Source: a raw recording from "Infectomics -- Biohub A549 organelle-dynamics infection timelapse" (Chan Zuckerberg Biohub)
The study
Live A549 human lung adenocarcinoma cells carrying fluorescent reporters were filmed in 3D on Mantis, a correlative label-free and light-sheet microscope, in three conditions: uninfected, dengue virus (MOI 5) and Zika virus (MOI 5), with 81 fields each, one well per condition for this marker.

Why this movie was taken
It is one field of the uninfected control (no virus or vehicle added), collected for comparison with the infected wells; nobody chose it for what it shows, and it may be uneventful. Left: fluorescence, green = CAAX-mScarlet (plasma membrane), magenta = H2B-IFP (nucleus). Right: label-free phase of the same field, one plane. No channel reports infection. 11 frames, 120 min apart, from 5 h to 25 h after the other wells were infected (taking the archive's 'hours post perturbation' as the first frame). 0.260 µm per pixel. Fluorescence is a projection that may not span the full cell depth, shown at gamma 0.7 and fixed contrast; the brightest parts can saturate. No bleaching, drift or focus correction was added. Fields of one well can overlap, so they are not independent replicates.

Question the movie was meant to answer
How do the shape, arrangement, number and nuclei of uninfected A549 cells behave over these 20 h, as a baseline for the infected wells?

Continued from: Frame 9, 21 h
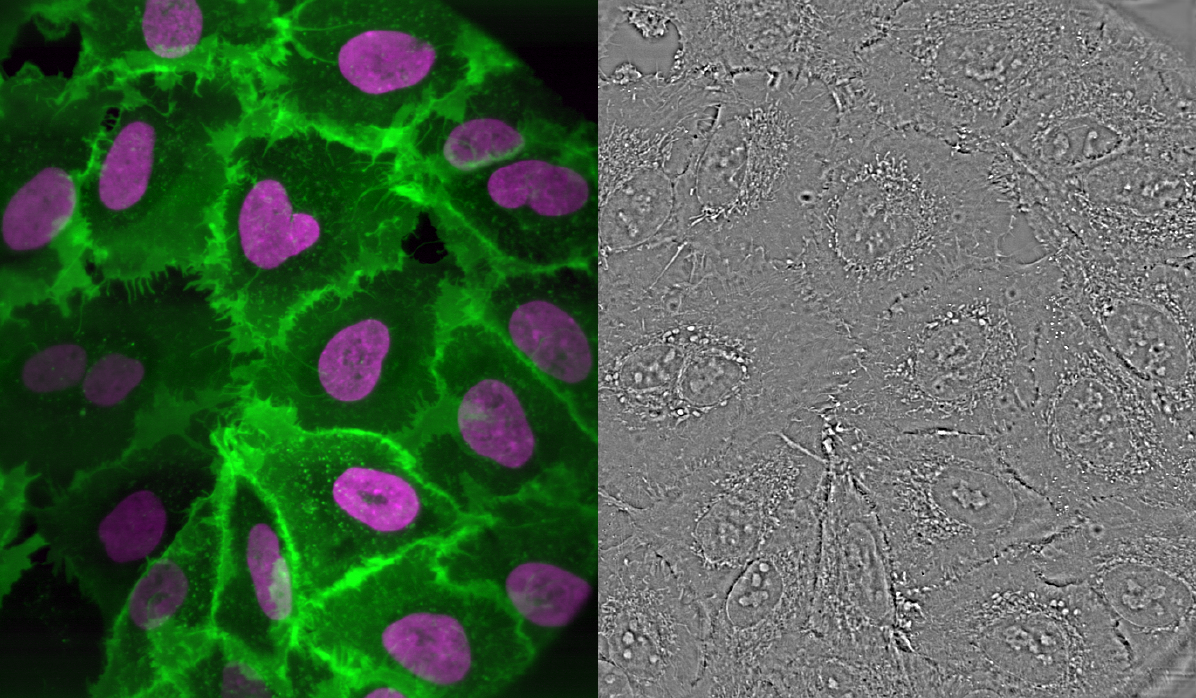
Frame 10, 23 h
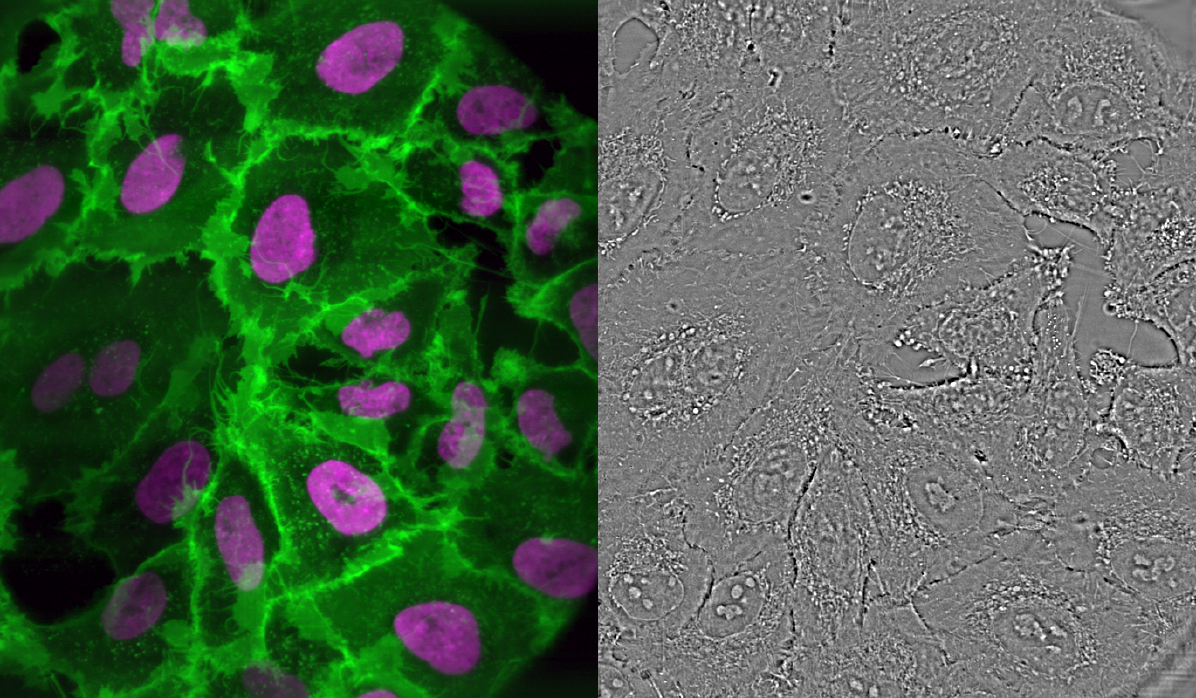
Three neighbouring cells have very probably divided since 21 h, all passing through mitosis between frames. The central cell's single large nucleus is replaced by two small, scalloped nuclei about 18 µm apart. The upper-right two-lobed nucleus has given way to two compact ones, brighter for their size, with a new CAAX border between them, and the lower-right nucleus has been replaced by two narrow, kinked or notched ones. In each case the two nuclei are each about half to two-thirds the mother's area and together carry about as much H2B as the mother, as expected of daughters in early G1 with decondensed chromatin. The upper-right pair therefore reflects a fresh division rather than late separation from the 13 h mitosis, whose visible nucleus still lies intact above it. Small H2B-positive blebs fringe a central and a lower-right daughter. At the upper edge another pair now flanks a CAAX border; division or an arriving neighbour could explain it.

The sheet has reopened among these daughters, where phase confirms a large new hole crossed by strands, probably retraction fibres or young protrusions. The three cells probably let go of their neighbours as they rounded, opening the sheet where they adjoin; retraction of those neighbours may contribute.

The heart-shaped nucleus has become a nearly smooth oval, so even its persistent notch was reversible.

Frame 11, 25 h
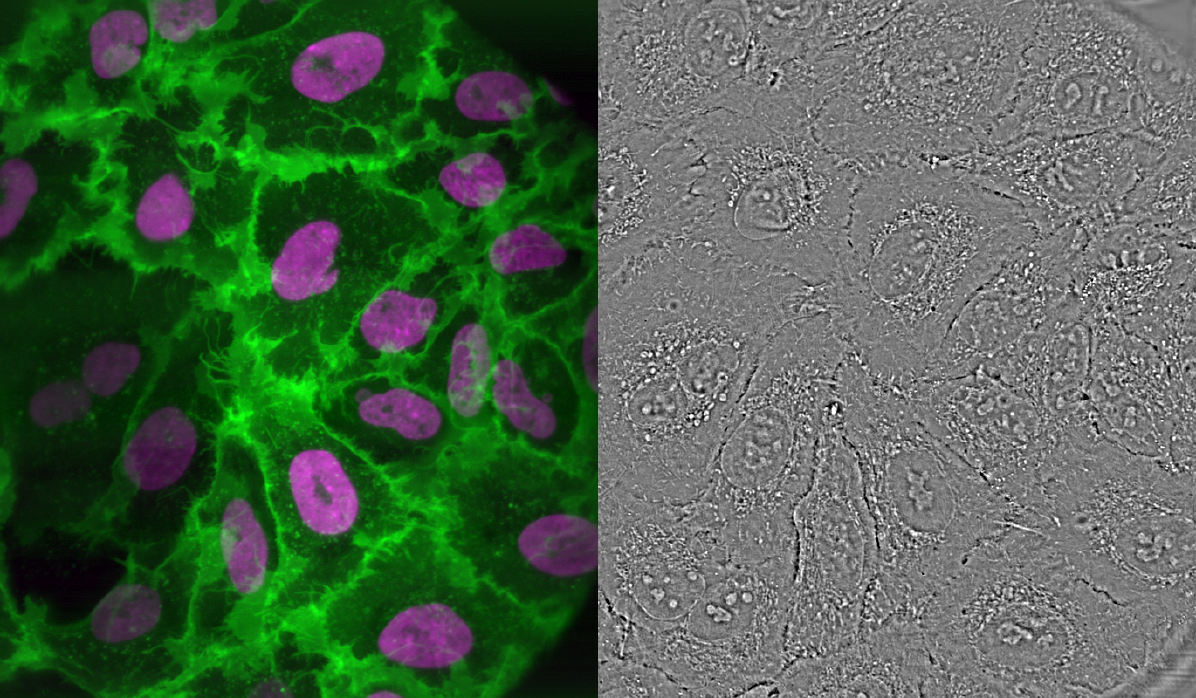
The neighbourhood of the three divisions has resealed: the probable daughters have flattened and respread, closing the clefts between them, and phase shows cytoplasm across the former right-hand hole. The central pair's nuclei have enlarged and moved from about 18 to 24 µm apart, with no condensed chromatin, as expected in G1. The upper-right pair has grown from about 145 to 205 µm² each, the same early-G1 expansion, which supports their recent division. Two of the six daughters carry a small, round H2B-positive body beside the nucleus, one in the central pair and one in the lower-right pair, where only blebs showed at 23 h; these could be nuclear blebs or micronuclei from missegregated chromatin.

The daughters themselves helped close the hole: one lower-right daughter has carried its nucleus about 15 µm up toward it and straightened, while CAAX signal over that nucleus suggests overlapping membrane.

The nucleus that had smoothed by 23 h is cleft again, so lobing comes and goes without virus. The dim cell's paired nuclei persist. As a baseline, this field shows continual motility, reversible gaps and repeated division.

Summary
These A549 cells formed a loose epithelial sheet that crawled, spread and remodelled its contacts, and largely closed its gaps without virus. At 5 h they bordered a wide cell-free space. Between 5 and 7 h the brightest-H2B cell crawled at least 40 µm into the lower group. Through 11 h, CAAX-mScarlet showed ruffles, spiky edges and contacts that parted and re-formed. The notched-nucleus cell advanced along the gap from 9 to 13 h, its nucleus moving about 40 µm, while the brightest-H2B cell advanced again and then reversed by 15 h. Protrusion therefore did not always bring lasting movement.

From 15 to 21 h, cells entering from the sides and spreading residents nearly sealed the gap, probably by actin-driven protrusion and contraction, which were unlabelled. An upper cell had condensed chromatin at 13 h and had left mitosis by 15 h; its second daughter was not identified. Three neighbouring cells, the central, the upper-right two-lobed and the lower-right cell, very probably divided between 21 and 23 h, when a hole opened among them. By 25 h their daughters had respread and the hole had resealed. The dark patch at lower left is not a gap: phase shows a nucleated cell there that is dark in both reporters.

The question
The movie answers partly. It clearly shows baseline shape and arrangement: sparse, ruffling cells at 5 h become a nearly continuous sheet by 21 h, which reopens where cells divide and reseals by 25 h. Nuclear shape is also well documented: indentation and lobing change between 11, 15, 21 and 25 h without infection.

Cell number is less clear. Roughly 15 visible nuclei become more than 20, but cells enter and leave the view and at least one cell lacks visible H2B, so this is not a proliferation rate. One mitosis is visible at 13 h, another is probable at the lower edge at 9 h, and three divisions are inferred at 23 h from nuclei replaced by pairs that share the mother's H2B. Two-hour intervals can hide others. I saw no obvious cell death. One field cannot represent the well or establish differences from infected wells.

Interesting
1. A deeply notched nucleus became three-lobed, heart-shaped, nearly smooth and then cleft again. Changing cytoskeletal forces acting on a compliant nucleus could explain this. I am confident of the shape changes, though less of identity after crowding, and the cause is a guess. Lamin A/C and actin imaging, with myosin inhibition at short intervals, would test it.

2. Three adjacent cells divided within the same two hours, and two of their six daughters carried small H2B-positive bodies by 25 h. The clustering could be chance or related cells cycling together, and the bodies could be blebs or micronuclei from missegregation. I am confident of the divisions, less so of the nature of the bodies. Lineage tracking at minute intervals with a lamin marker would test both, a useful control before nuclear fragments are blamed on virus.

3. The dim cell kept two nuclei that moved together for 20 h, with no clear CAAX border between them, and is probably binucleate from earlier failed cytokinesis or fusion. Refractile granules around them are few at 5 h, clearer by 9 h and larger and more numerous from 15 h. They may be lipid droplets, lysosomes or lamellar bodies; A549 cells are known to form multilamellar bodies in long culture [PMC5085087]. My confidence in accumulation is low to moderate, because a single phase plane is sensitive to focus and cell thickness. Three-dimensional membrane imaging and DNA content would test binucleation, and BODIPY, LysoTracker and ABCA3 labelling with phase stacks would test the granules.

